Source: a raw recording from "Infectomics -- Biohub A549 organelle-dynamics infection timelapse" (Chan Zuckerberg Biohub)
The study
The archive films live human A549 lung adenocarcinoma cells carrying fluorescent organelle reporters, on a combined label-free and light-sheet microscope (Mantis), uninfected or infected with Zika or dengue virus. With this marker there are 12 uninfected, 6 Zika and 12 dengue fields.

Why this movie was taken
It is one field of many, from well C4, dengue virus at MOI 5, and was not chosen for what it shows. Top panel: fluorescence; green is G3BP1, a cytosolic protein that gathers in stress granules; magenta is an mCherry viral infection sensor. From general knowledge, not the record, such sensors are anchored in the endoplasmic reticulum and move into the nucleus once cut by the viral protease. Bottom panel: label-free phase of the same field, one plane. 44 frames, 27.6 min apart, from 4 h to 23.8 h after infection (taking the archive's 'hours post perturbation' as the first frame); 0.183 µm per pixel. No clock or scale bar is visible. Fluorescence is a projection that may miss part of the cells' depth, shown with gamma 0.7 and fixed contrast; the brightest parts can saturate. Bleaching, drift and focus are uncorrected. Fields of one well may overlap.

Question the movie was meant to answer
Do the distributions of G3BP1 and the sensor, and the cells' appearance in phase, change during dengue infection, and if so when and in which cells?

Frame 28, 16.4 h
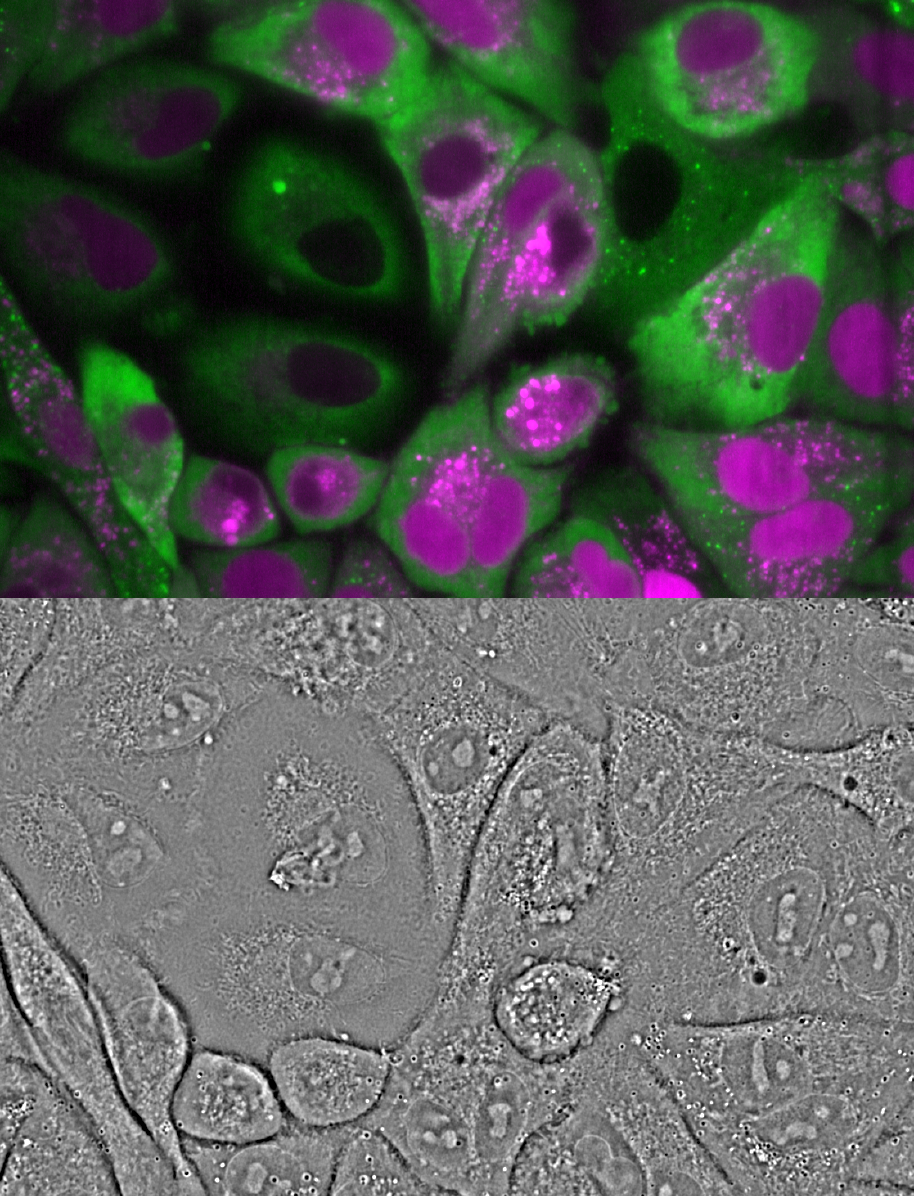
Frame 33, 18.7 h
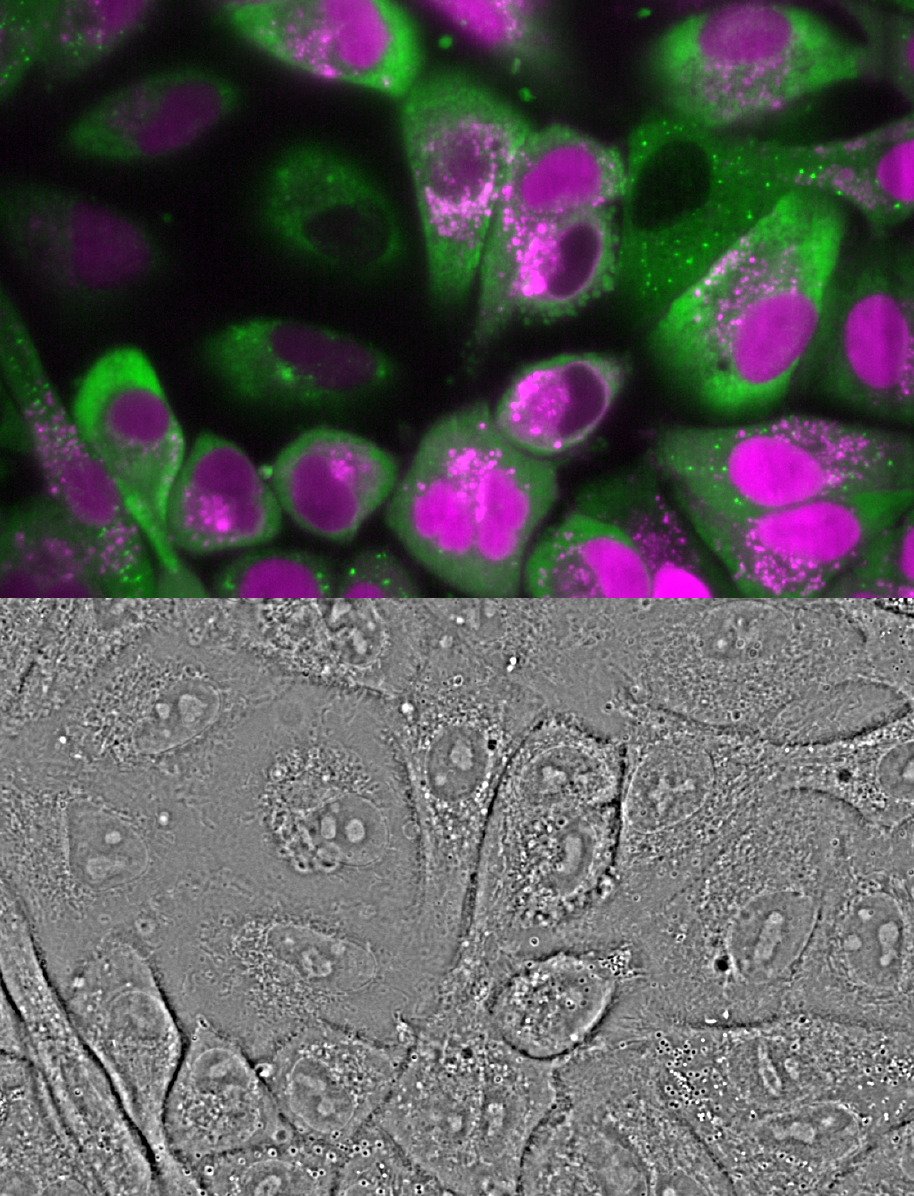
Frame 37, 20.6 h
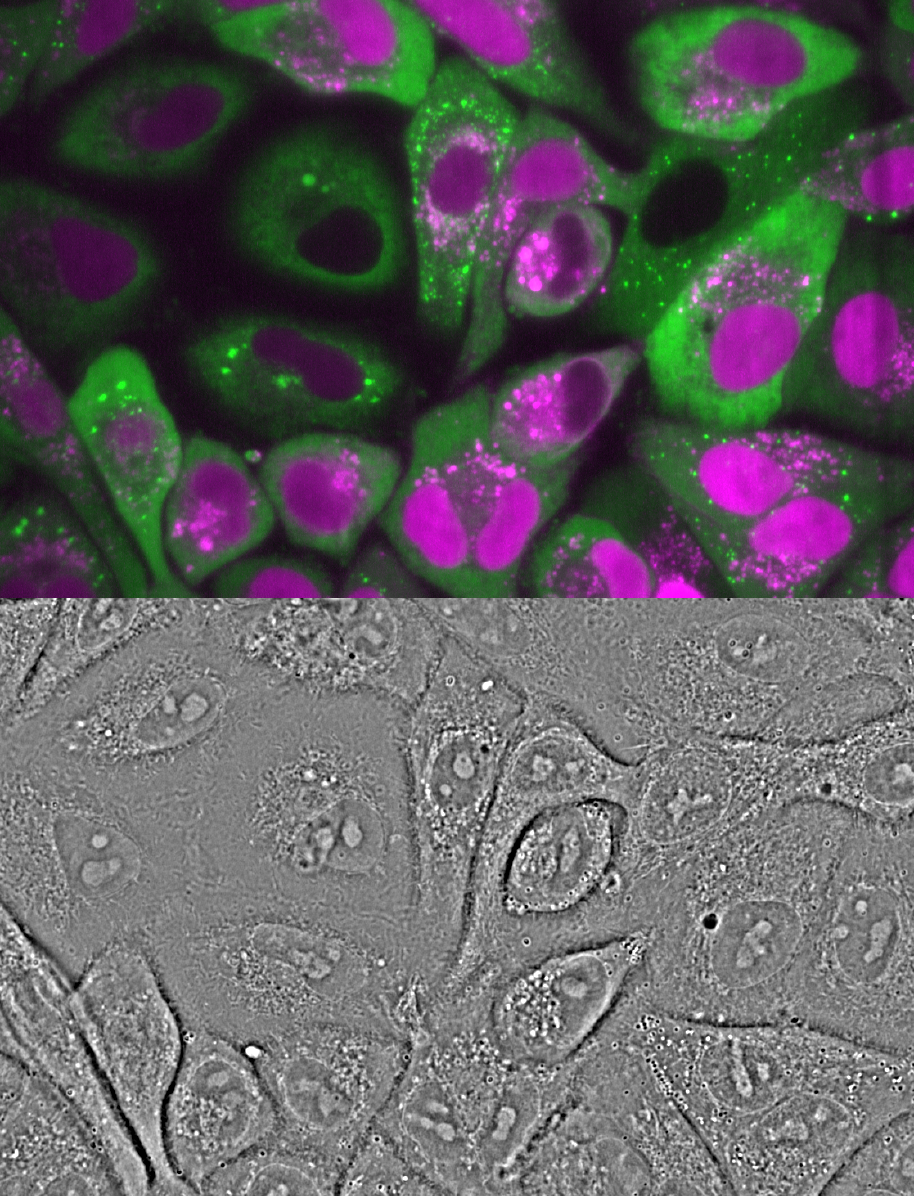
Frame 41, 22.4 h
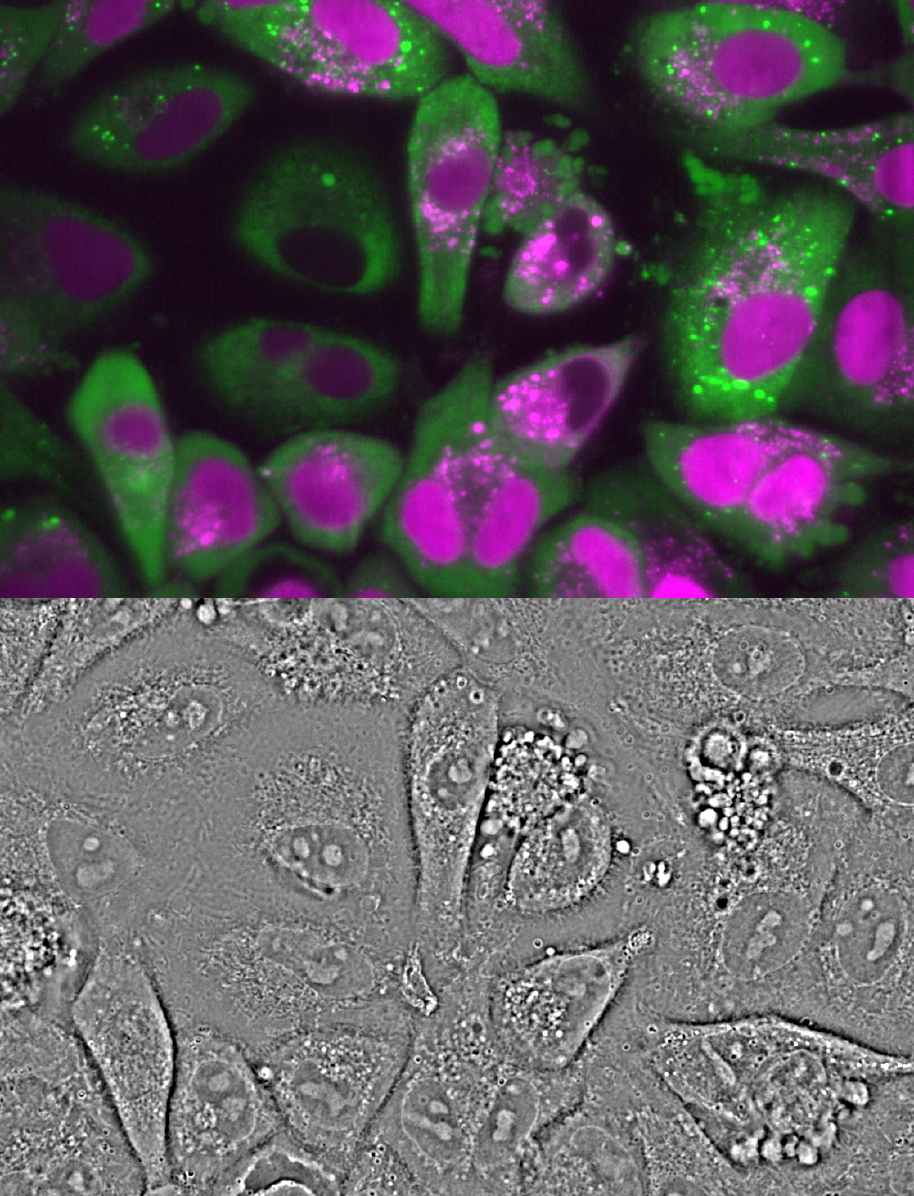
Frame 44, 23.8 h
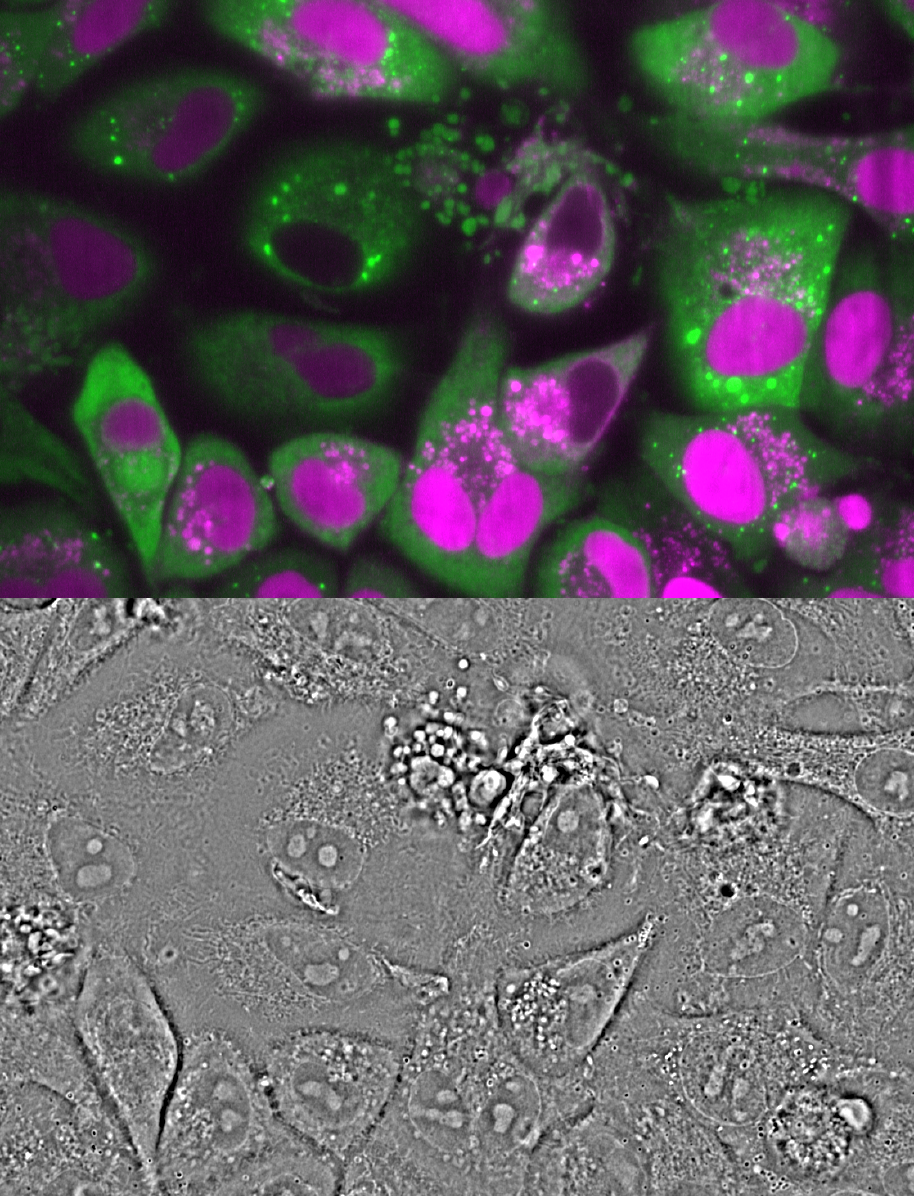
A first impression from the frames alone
Collapse passes from cell to touching cell in order, roughly 50 minutes apart, skipping the blebber. Seen: the sensor-free cell contracts by 21.5 h, the spread neighbour by 22.4 h and the tall cell by 23.3 h (notes), in spatial order along one row. Nuclear sensor differs greatly among them (none, clear, weak), so order of death does not follow apparent protease activity. Inference: a local signal such as TNF family ligands, interferon or corpse contents could relay death, or a shared infection time could do it. Three cells may also line up by chance, and two other deaths lie elsewhere.

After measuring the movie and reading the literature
Three touching infected cells die in order
In one dengue-infected field three touching cells collapsed one after another about 55 minutes apart, but three more cells died off the row in the same hours, most touching neighbours survived, and none of 16 collapses in four other dengue fields was followed by such a step, so chance is the simplest account, though a weak relay cannot be ruled out.

What is untested comes first: nothing here measures caspases, death ligands or infection dose per cell, and I used 5 of 12 dengue fields and 1 of 12 uninfected fields. Cause cannot be settled.

What is seen: late in dengue infection three touching cells contract, bleb and break up in spatial order. The sensor-free cell goes at 21.5 h, its spread neighbour at 22.4 h, the tall cell beyond at 23.3 h, two frames apart each time, with persistent corpses in both channels. The blebber beside them survives. Single-plane phase and projected fluorescence agree, so projection did not make the sequence.

The relay reading is not supported. Three of the field's six deaths lie off the row, and one of these preceded it. Three other cells bordering the first corpse had not collapsed 2.3 h later. The tall cell, last to die, already carried G3BP1 puncta three frames before the first collapse in the row; its stress began earlier, for reasons not measured. The spread neighbour showed no clear puncta, so this is not a common prelude.

The claim that death order ignores protease activity is weak. The first cell has no visible mCherry and cannot be read. Of the two that can, the higher died first, and the spared blebber was lowest; but surviving cells matched or exceeded them. The sensor neither explains nor excludes the order.

Is it more than chance? One test says perhaps: random placement among about 28 cells gives such a chain in 2-4% of draws, although after the fact; shuffling times gives 10%. The other fields say no: of 21 collapses with time left to watch, 2 were followed by a near neighbour within two frames, both in this row, and 0 of 16 elsewhere (95% upper limit 21%). Close pairs in space and time numbered 2 against 1.7 expected (P=0.59), unchanged for interior deaths only (P=0.67). In simulations this test finds a planted 50% relay in 96% of runs, but a 20% relay in only 49%. A strong relay is disfavoured; a weak one is open. The uninfected field opened showed no such collapse in the frames viewed.

The nearest opened paper is contact-dependent bystander apoptosis in hepatitis C culture (PMC5156923); interferon-driven bystander death is known for La Crosse virus (PMC7150866). Neither times death from cell to cell. What remains new is a single row of three. The record reports nothing on it.

Conclusion: a real sequence, most likely coincidence within a late wave of infection-associated deaths; propagation about 8%.

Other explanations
1. Local relay by ligand, interferon or corpse contents: about 8-10%. For: order, contact, near-equal spacing, 2-4% by random placement. Against: neighbours spared, 0 of 16 elsewhere, tall cell stressed beforehand. Mechanism untested.
2. Shared local dose or timing of infection, no signalling: about 12%. For: both sensor-positive members had rising nuclear signal, higher died first; the spared blebber was lowest. Against: cells at 51-63 and 32-37 survived; the first cell is unreadable.
3. Mechanical link: the spread neighbour's arm stays attached to the sensor-free cell (frames 35-39), retracts in 40, and the cell collapses in 41. One case, under 5%.
4. Phototoxicity or culture artefact: unlikely alone; the one uninfected field showed no comparable collapse, only mitoses and one persistent round body. One control field cannot exclude it.
5. Projection, averaging, excerpting: cannot create the sequence, because single-plane phase and projected fluorescence agree and corpses persist. It can affect fine puncta, apparent contact (overlap in projection) and deaths cut by field edges. The excerpt itself, a short late window in one chosen field, makes chance alignment look special.

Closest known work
Nearest opened: PMC5156923 (passages): in hepatitis C virus-infected hepatoma co-cultures, bystander apoptosis needs cell-cell contact. Same: flavivirus family, contact dependence. Differs: populations, HCV, no timed cell-to-cell order.
PMC7150866 (opened, passages): La Crosse virus in keratinocytes; IFN-beta kills uninfected bystanders; soluble, population level.
PMC3779319 (abstract only): apoptotic cells induce apoptosis through TNF in the fly wing disc; not viral.
PMC11947162 (abstract only): ferroptosis spreads through membrane contacts; different death type.
PMC11639682 (abstract only): ferroptotic trigger waves at 5.5 µm/min; here the steps would be roughly 0.3-0.5 µm/min.
Left as new: one timed row of three cells, not separable from chance. No dengue paper with neighbour-timed death appeared; that is a limited search. The label 'not real' refers to the relay as a pattern beyond chance, not to the three deaths.

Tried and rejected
Phase local-variance corpse detector flagged live-cell edges as readily as corpses; deaths were marked by eye instead. Field-wide G3BP1 puncta counts were dominated by background and focus, the uninfected field reaching similar counts; not used. Template tracking of the sensor-free nucleus drifted, and which of the two lower-right cells died was confused; not used. At 125 px the random-placement test gives 0.5%, but the observed row does not count as a chain there, so that value is not used. A main-field-only shuffle (2 vs 1.3 expected, P=0.43) is uninformative because all six deaths fall in six frames. The pair list of a check includes two pairs tied to old corpse positions (6 and 12 µm), which are not living contacts.

